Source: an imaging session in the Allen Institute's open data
# When a sprinting mouse brakes to answer, its visual cortex goes quiet

This mouse did its visual task at a sprint. It covered about two kilometres in an hour, and to report that a picture had changed it first skidded to a halt. Each time, its primary visual cortex gave a brisk response to the new picture and then fell into a lull. About a quarter of a millimetre below the surface, the ongoing signal of the neurons almost vanished, usually before the tongue had touched the spout. On average, the next flash of the picture drew less than a third of its usual response.

The same session holds a second puzzle. The mouse never once answered one of the eight pictures, although its cortex identified that picture every time.

## The circuit and the task

Primary visual cortex (V1) receives signals from the eye through the thalamus. They arrive mainly in layer 4, pass up to layers 2 and 3, and leave through those layers and the deeper ones. In mice the strength of the response depends on what the body is doing. Running enlarges visual responses in both thalamus and cortex (Aydın et al., 2018).

The animal was a six-month-old female, held by the head and free to run on a disc-shaped wheel. Its neurons, excitatory and inhibitory alike, made a calcium indicator concentrated in the cell body. A two-photon microscope followed 3,833 of them, about nine times a second, in eight planes stacked from 48 to 326 µm deep under one 0.4 mm square of V1. Activity is given as percent fluorescence above each cell's baseline, its usual low level, which need not mean silence.

The top plane held the scattered cells typical of layer 1. Cell bodies were smallest at 206 and 247 µm and distinctly larger at 326 µm. I therefore take the planes near 247 µm to be probably layer 4, and the deepest to be near the top of layer 5. No marker confirms this.

A natural picture flashed for a quarter of a second every 0.75 s, with grey in between. After several repeats another picture took its place, and a lick within 0.75 s earned water. Ten changes that came with free water are left out here. This is the training stage at which photographs replace simple stripes (Garrett et al., 2020). Five minutes of plain grey came before and after the task, and a short film closed the session. All numbers below come from this one session unless another study is named.

## The answer begins in the legs

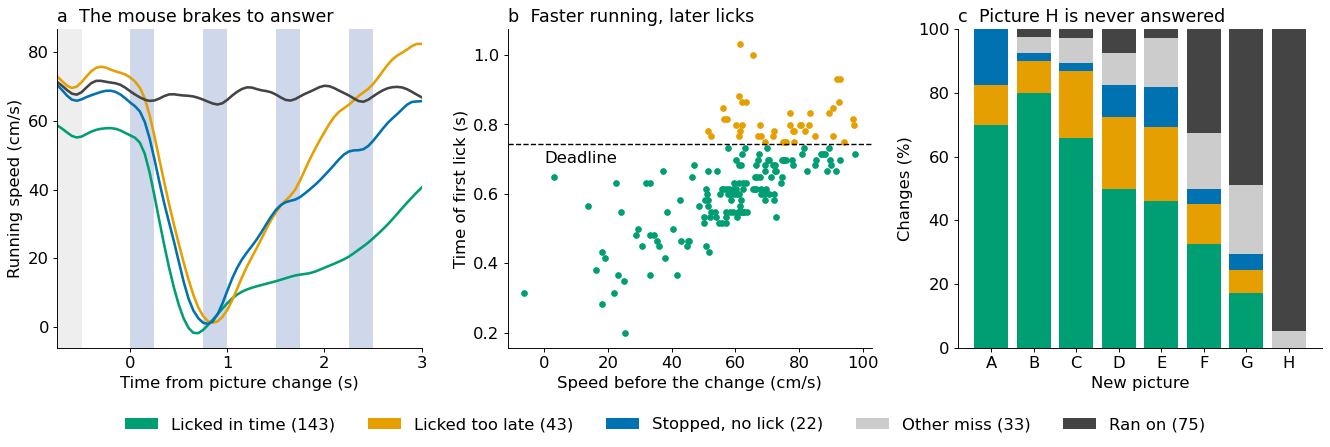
*Behaviour at 316 picture changes. Shaded bars mark flashes. Pictures are lettered by how often they drew a stop or a lick.*

The mouse ran at a median of 62 cm/s and was moving 95% of the time. It earned water on only 143 of 316 changes (45%), yet it was not guessing, for it licked in time at just one of 43 sham changes.

Many of its misses were failures to stop in time. Of 175 answers begun at a run, 173 involved braking to a near standstill. Braking was under way about 0.18 s after the change, whether or not the lick would be in time. The lick came at a median of 0.64 s, and every extra 10 cm/s of speed delayed it by 48 ms. Below 50 cm/s none of 35 licks was late. Above 80 cm/s, half of 30 were.

In all, 43 licks just missed the deadline, and on another 22 changes the mouse stopped without licking. Together these make up 38% of the scored misses. Only 5% of ordinary repeats drew a stop, so it had evidently noticed most of these changes. On 75 others it ran straight on. Mice commonly stop running to lick in this task (Garrett et al., 2020), and the likely cost here is simply mechanical: a faster wheel takes longer to halt. The mixture of outcomes helps to tell seeing, stopping, licking and drinking apart.

## A stop removes the background activity of the middle layer

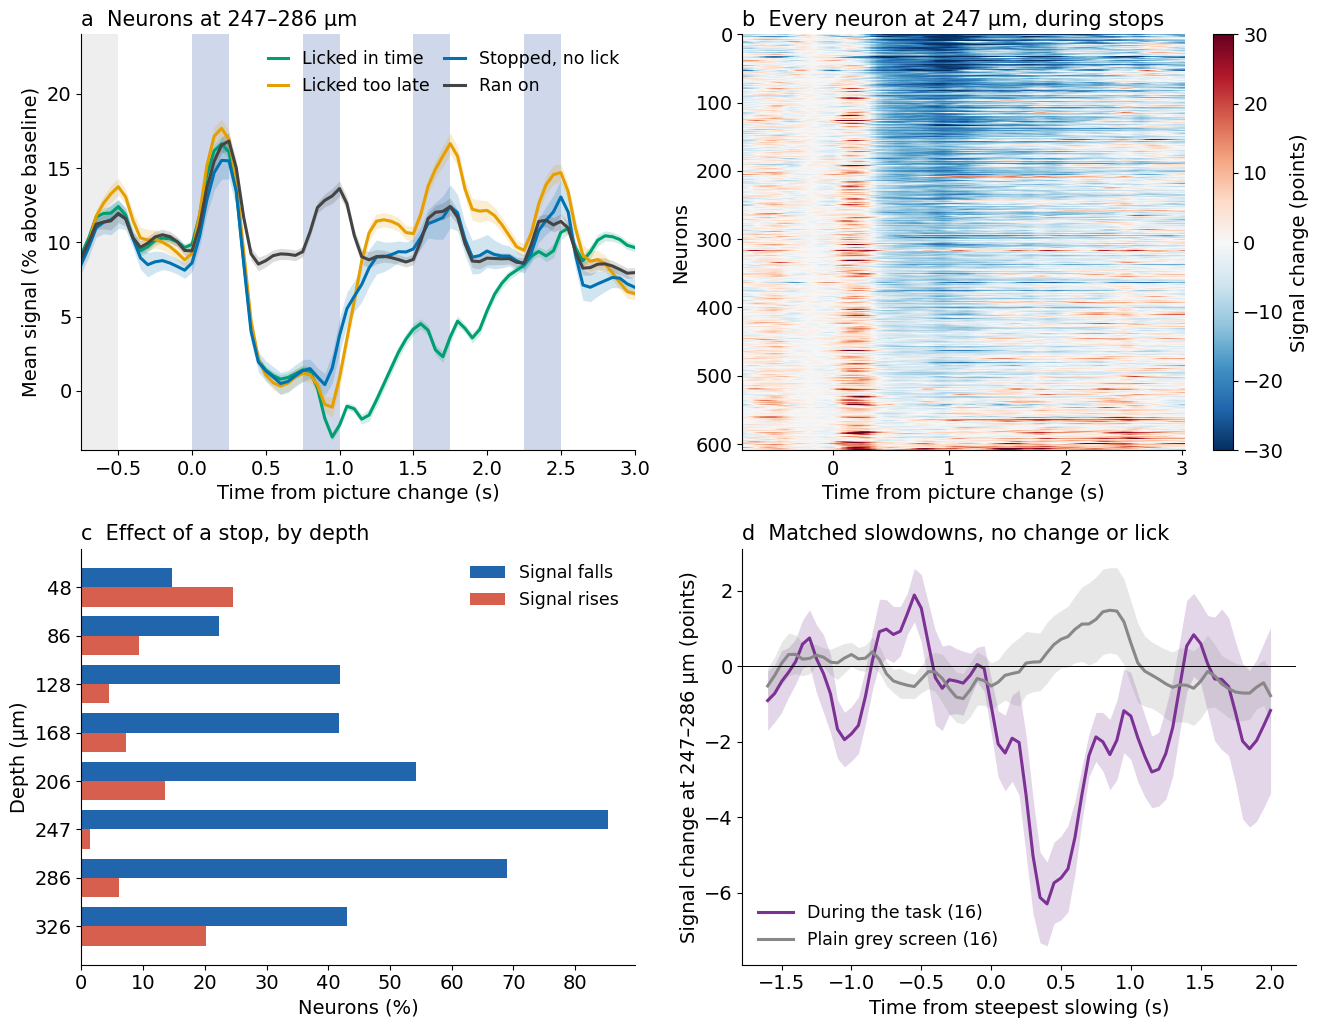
*The lull. Bands show standard errors. In b, neurons are ordered by one half of the stops and shown for the other half. A point is one percentage point of fluorescence.*

While the mouse ran, neurons at 247–286 µm stayed active between flashes, averaging 10.1% above baseline. Half a second or so after a change that made the mouse stop, they averaged 1.3%. Their signal fell on every one of 195 such stops, and by the same amount early and late in the hour. When the mouse ran on, it held at 9.0%.

Across all depths, 50% of neurons reliably lost signal during a stop and 9% gained it. With equal numbers of trials, 36% fell on stops against 7% on changes the mouse ran through. The effect had a clear peak in depth. It took in 22% of neurons at 86 µm, 85% at 247 µm and 43% at 326 µm. At 48 µm more cells rose than fell, 25% against 15%, but even that plane was less active on average than when the mouse ran on. The upper four planes had less background signal to lose and were imaged with a separate beam, which probably explains part of this profile.

The lull opened about 0.35 s after the change, as the response to the flash ended, and was nearly complete by 0.45 s. It thus followed the start of braking and preceded most licks. Its timing shifted by less than 0.02 s between early and late licks that were 0.24 s apart. It was equally deep when the mouse stopped without licking, so neither tongue contact nor water causes it.

It did last longer after a reward. After an unrewarded stop the neurons were halfway back by 1.1 s after the change. When the mouse stayed to drink, they took until about 2 s.

## Slowing down is not the whole story

A hard stop could jolt the brain out of focus, or the lull could be nothing more than the loss of running. Neither seems a full explanation.

On the plain grey screen the same neurons were nearly as active as in the task, at 8.7% above baseline. Yet 16 slowdowns there left their signal unchanged (+0.3 ± 0.7 points). Sixteen slowdowns of matching size during the task, with no picture change and no lick, lowered it by 5.0 ± 1.1 points. Twelve slowdowns during the film produced no average fall. These samples are small, and the slowdowns were gentler than the stops made to answer. Only four on the grey screen ended in a true standstill, and in three of those the signal did dip.

The lull needed no hard braking. On 15 answers begun below 25 cm/s, the signal still fell from 6% above baseline to just below it. At 247 µm the cell bodies dimmed by 6% during stops, against 3% for the tissue around them, and the cells with the most background activity lost the most (rank correlation 0.76). This points to a loss of activity, though tissue movement may contribute.

My best guess is that a steady drive from the thalamus is being withdrawn. In other experiments, a lit grey screen drives a fast thalamic rhythm that is strongest in layer 4, grows with running and is suppressed by visual contrast (Saleem et al., 2017). The effect of running on V1 is also known to differ between darkness and visual stimulation (Pakan et al., 2016). Flashes and braking together might shut down a drive that slowing alone leaves standing.

Two other accounts fit. A signal tied to the intention to answer could recruit local inhibition. Or the mouse might narrow or move its eyes when it goes for the spout. No pupil or eye measurements were available, so that possibility stays open, as does a sudden change in arousal.

## The next flash meets a weakened cortex

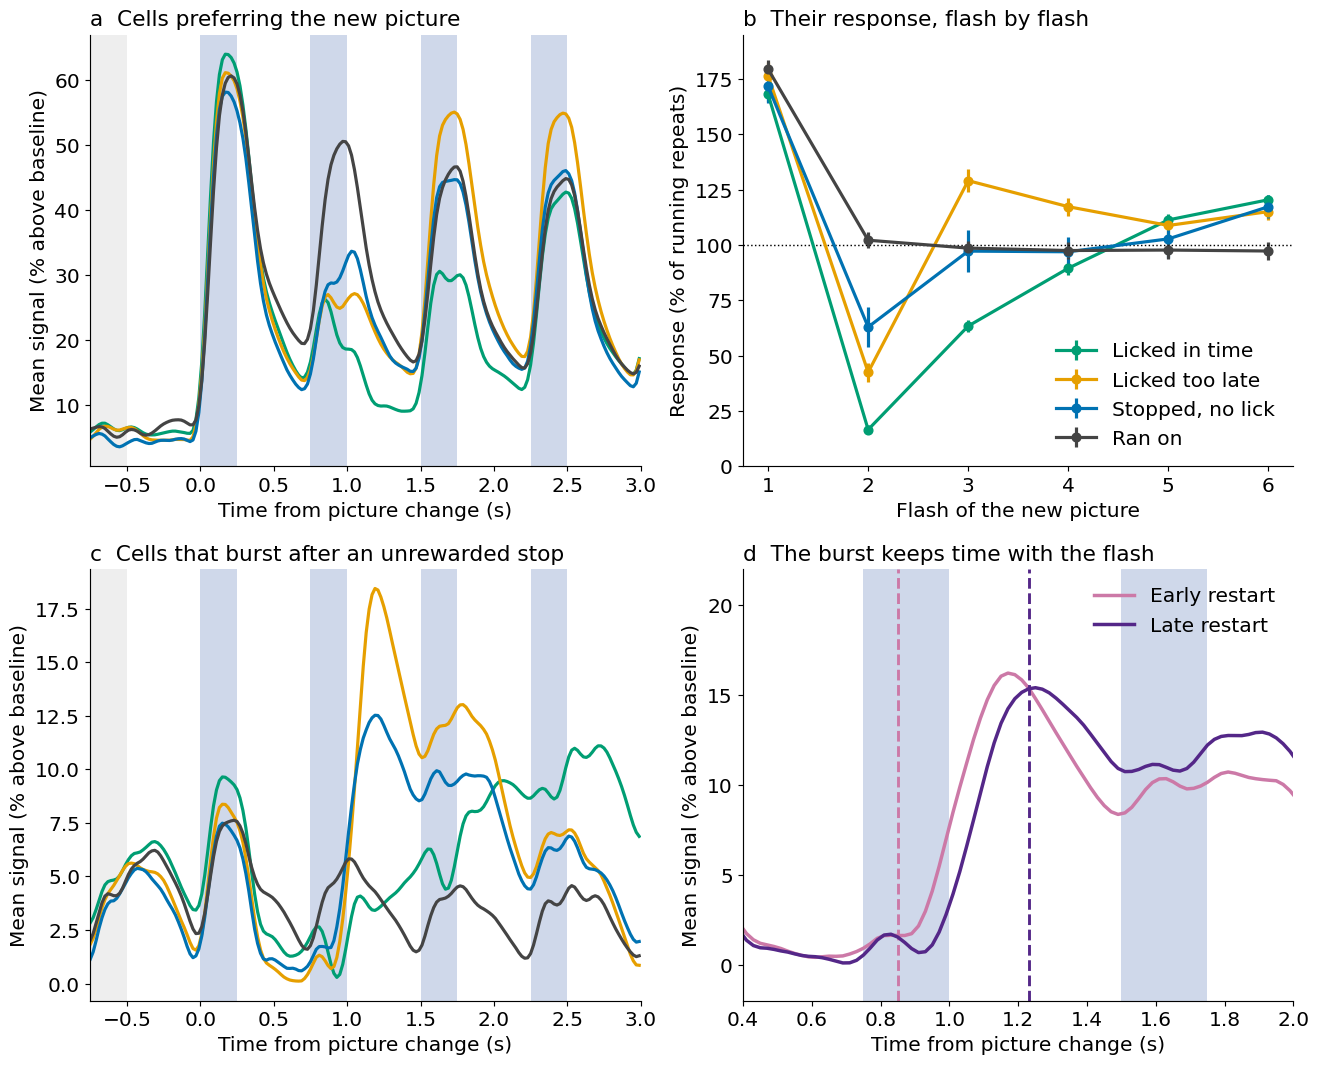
*Responses around a stop. In b, 100% is the response to a much-repeated picture while the mouse runs. Panels c and d show trials not used to pick out the cells. Dashed lines in d mark when the wheel picked up speed again, in the earliest and latest thirds of unrewarded stops.*

A set of 567 neurons responded strongly and selectively to one picture or another. Their response to the first flash of that picture was much the same whether the mouse went on to stop or not: 173% and 179% of their usual response to a repeat.

The second flash separated the two cases. If the mouse ran on, the cells gave 102%. If it had stopped, they gave 27%, and 74% of the cells lost more than half their response. The gap remained when the picture was held constant. For picture F the figures were 79% and 17%, and for picture G, 94% and 37%. Unlike the lull, this loss depended on how the answer ended. The cells gave 63% after a stop without a lick, 43% with a late lick and 17% with a rewarded one.

Recovery also followed behaviour. After a late lick the mouse set off at once, and the third flash already drew 129%. While it drank, responses climbed through 63% and 90%, regaining full strength only on the fifth flash. During a few long standstills, mostly spent licking, responses were about half the running level. Stillness or licking may therefore account for much of the loss, with the abrupt stop adding to it.

The cortex was weakened but not blind. Calcium lingers from the first flash, so only the fresh rise in signal shows what the second one delivered. Matched against the patterns seen at a run, that rise identified the picture 36% of the time from 100 random neurons, against 86% for repeats at a run and 14% by chance. The whole population was right 78% of the time, so the eyes were usually at least partly open. The pattern across cells also changed, correlating only about 0.5 with the running pattern after allowing for noise. A shift of gaze could do that.

Two processes therefore shrink the response after a change. One is ordinary adaptation, which in these cells was nearly complete after a single flash and is often attributed to synapses that weaken with use (Hu et al., 2021). Among all well-driven cells, a new picture outdid a repeated one 1.6-fold at 247 µm and 2.7-fold at 86–128 µm, as expected if adaptation accumulates from layer to layer. The other process comes with the animal's own answer. An average over rewarded trials would merge the two and greatly overstate adaptation at the second flash.

## A burst that looks like disappointment keeps time with the pictures

When a late lick brought no water, 173 neurons (4.5%) burst about 0.4 s later, as panel c above shows. Most lay between 168 and 247 µm. Such cells reached 16% above baseline after late licks, against 4% at the same moment after rewarded licks or when the mouse ran on.

This resembles a signal for a missing reward, but the cells did not need a failed lick. They reached 12% when the mouse stopped and set off again without licking, and 11% as it gathered speed after drinking. They also rose from 4% to 9% around slowdowns on the grey screen, when no water was on offer.

Nor did the burst simply mark the return to running. Between stops whose restarts were 0.38 s apart, it shifted by only 0.06 s (panel d). It rose as the second flash gave way to grey, about a second after the change. These cells mostly favoured a slow pace, and on the grey screen their rise began while the mouse was still slowing. During ordinary repeats they were most active just after each flash ended, about twice as much at 25–45 cm/s as above 70 cm/s.

My guess is that the burst is a response to the picture's disappearance, enlarged when the mouse is moving slowly and emerging from the lull. An eye movement at a fixed point in the answer could also contribute, since rapid eye movements send V1 a non-visual input through the pulvinar, a higher thalamic nucleus (Miura and Scanziani, 2022).

## The cortex identifies a picture that the mouse ignores

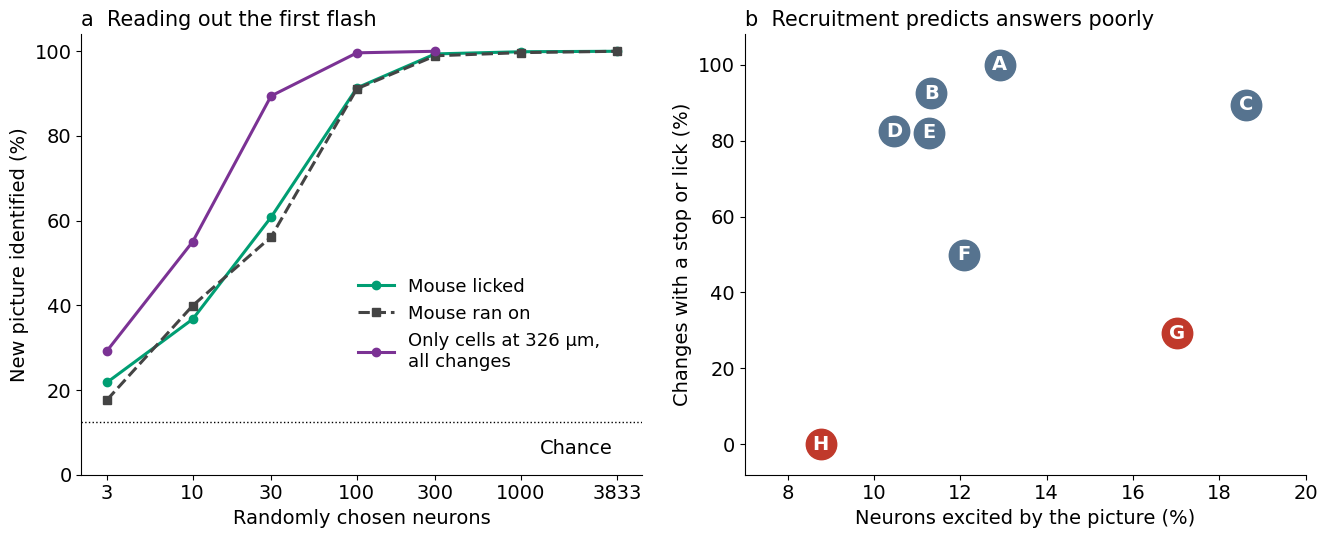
*Left, accuracy of a simple weighted sum of neurons on trials it was not trained on. Right, each picture's recruitment of neurons against the mouse's response to it.*

The mouse licked at none of 38 changes to picture H, and ran straight through 36 of them. Yet it licked at 32 of 39 changes away from H. The same pairs of pictures were thus easy in one direction and went unanswered in the other.

V1 had the information. Half of its neurons were clearly excited by at least one picture, and half of those by only one. Thirty random neurons identified the new picture among eight 59% of the time, 100 neurons 91%, and 300 neurons 99%. The large cells at 326 µm were the most informative: 30 of them reached 89%, against 51% for 30 cells at 247 µm. A hundred neurons scored 91% whether the mouse licked or ran on. The full population was right on every change, including every H, within about 0.18 s.

Telling a change from a repeat took more cells, with 79% correct from 100 neurons and 92% from 1,000. The full population flagged 92% of changes to H, while mistaking no more than 5% of repeats for changes. That required weights learned with examples of H. Weights learned from the other seven pictures caught under 40%, although B and D, which the mouse answered readily, also fared poorly when left out.

Lopsided errors are known in this task, and are partly reproduced by a model in which adapting synapses supply the memory of the previous picture (Hu et al., 2021). If the mouse simply waited for a surge of activity, weak pictures should go unanswered. H fits, since it excited the fewest neurons, 9%. Picture G does not. It excited 17% and drew a stop or lick on only 29% of changes, whereas picture A excited 13% and always drew one. Across just eight pictures, the size of the population response did not predict the rate of answering.

The failure may lie in how later circuits weight these neurons, which training may not yet have evened out. Alternatively, the mouse may rely on a part of the picture that this small patch of V1 does not see.

## Speed matters most near a standstill

Once the mouse was running briskly, more speed did little to the total. The mean signal at 247–286 µm stayed at 9–10% from about 35 cm/s to beyond 90 cm/s. Over that range, responses to preferred pictures grew only from 90% to 108% of their usual size.

Individual neurons did follow speed, in opposite directions. With picture and slow drift accounted for, 18% became more active as the mouse sped up and 31% less active. The effects were weak, with a typical correlation of 0.10 in these cells, but preferences held across the two halves of the task (correlation 0.78). At 168 µm, cells favouring slower running outnumbered those favouring faster by 42% to 13%. At 247 µm the two kinds were about equally common. Together, 100 neurons accounted for about a third of the variation in speed, and the whole population for 74%.

At low speeds the total gave way, even with no lick or recent change. During the task, the signal between flashes at 247–286 µm was 6% at 15–25 cm/s and 4% below that. In the few long standstills, mostly spent licking, it stayed near 3%. The cells that lost most at low speed tended to be those that lost most in the lull (correlation 0.54). Much of the lull may therefore be a rapid entry into the state this cortex adopts whenever the mouse is nearly still in front of the flashing pictures.

A cell's preference at a run was a poor guide to this, for neurons that fell quiet at a stop included at least as many favouring slow running as fast. Movement thus seems to act in two ways. At a run, changes of pace redistribute activity among cells, perhaps along with arousal. Near a standstill much of the population turns down together, most abruptly when the mouse halts to answer. By then the first flash has been registered at full strength and the decision is already in the legs.

## Work cited

Aydın et al., 2018, Nature Communications (PMC6242985). Garrett et al., 2020, eLife (PMC7043888). Hu et al., 2021, PLoS Computational Biology (PMC8480767). Miura and Scanziani, 2022, Nature (PMC9534749). Pakan et al., 2016, eLife (PMC5030095). Saleem et al., 2017, Neuron (PMC5263254).

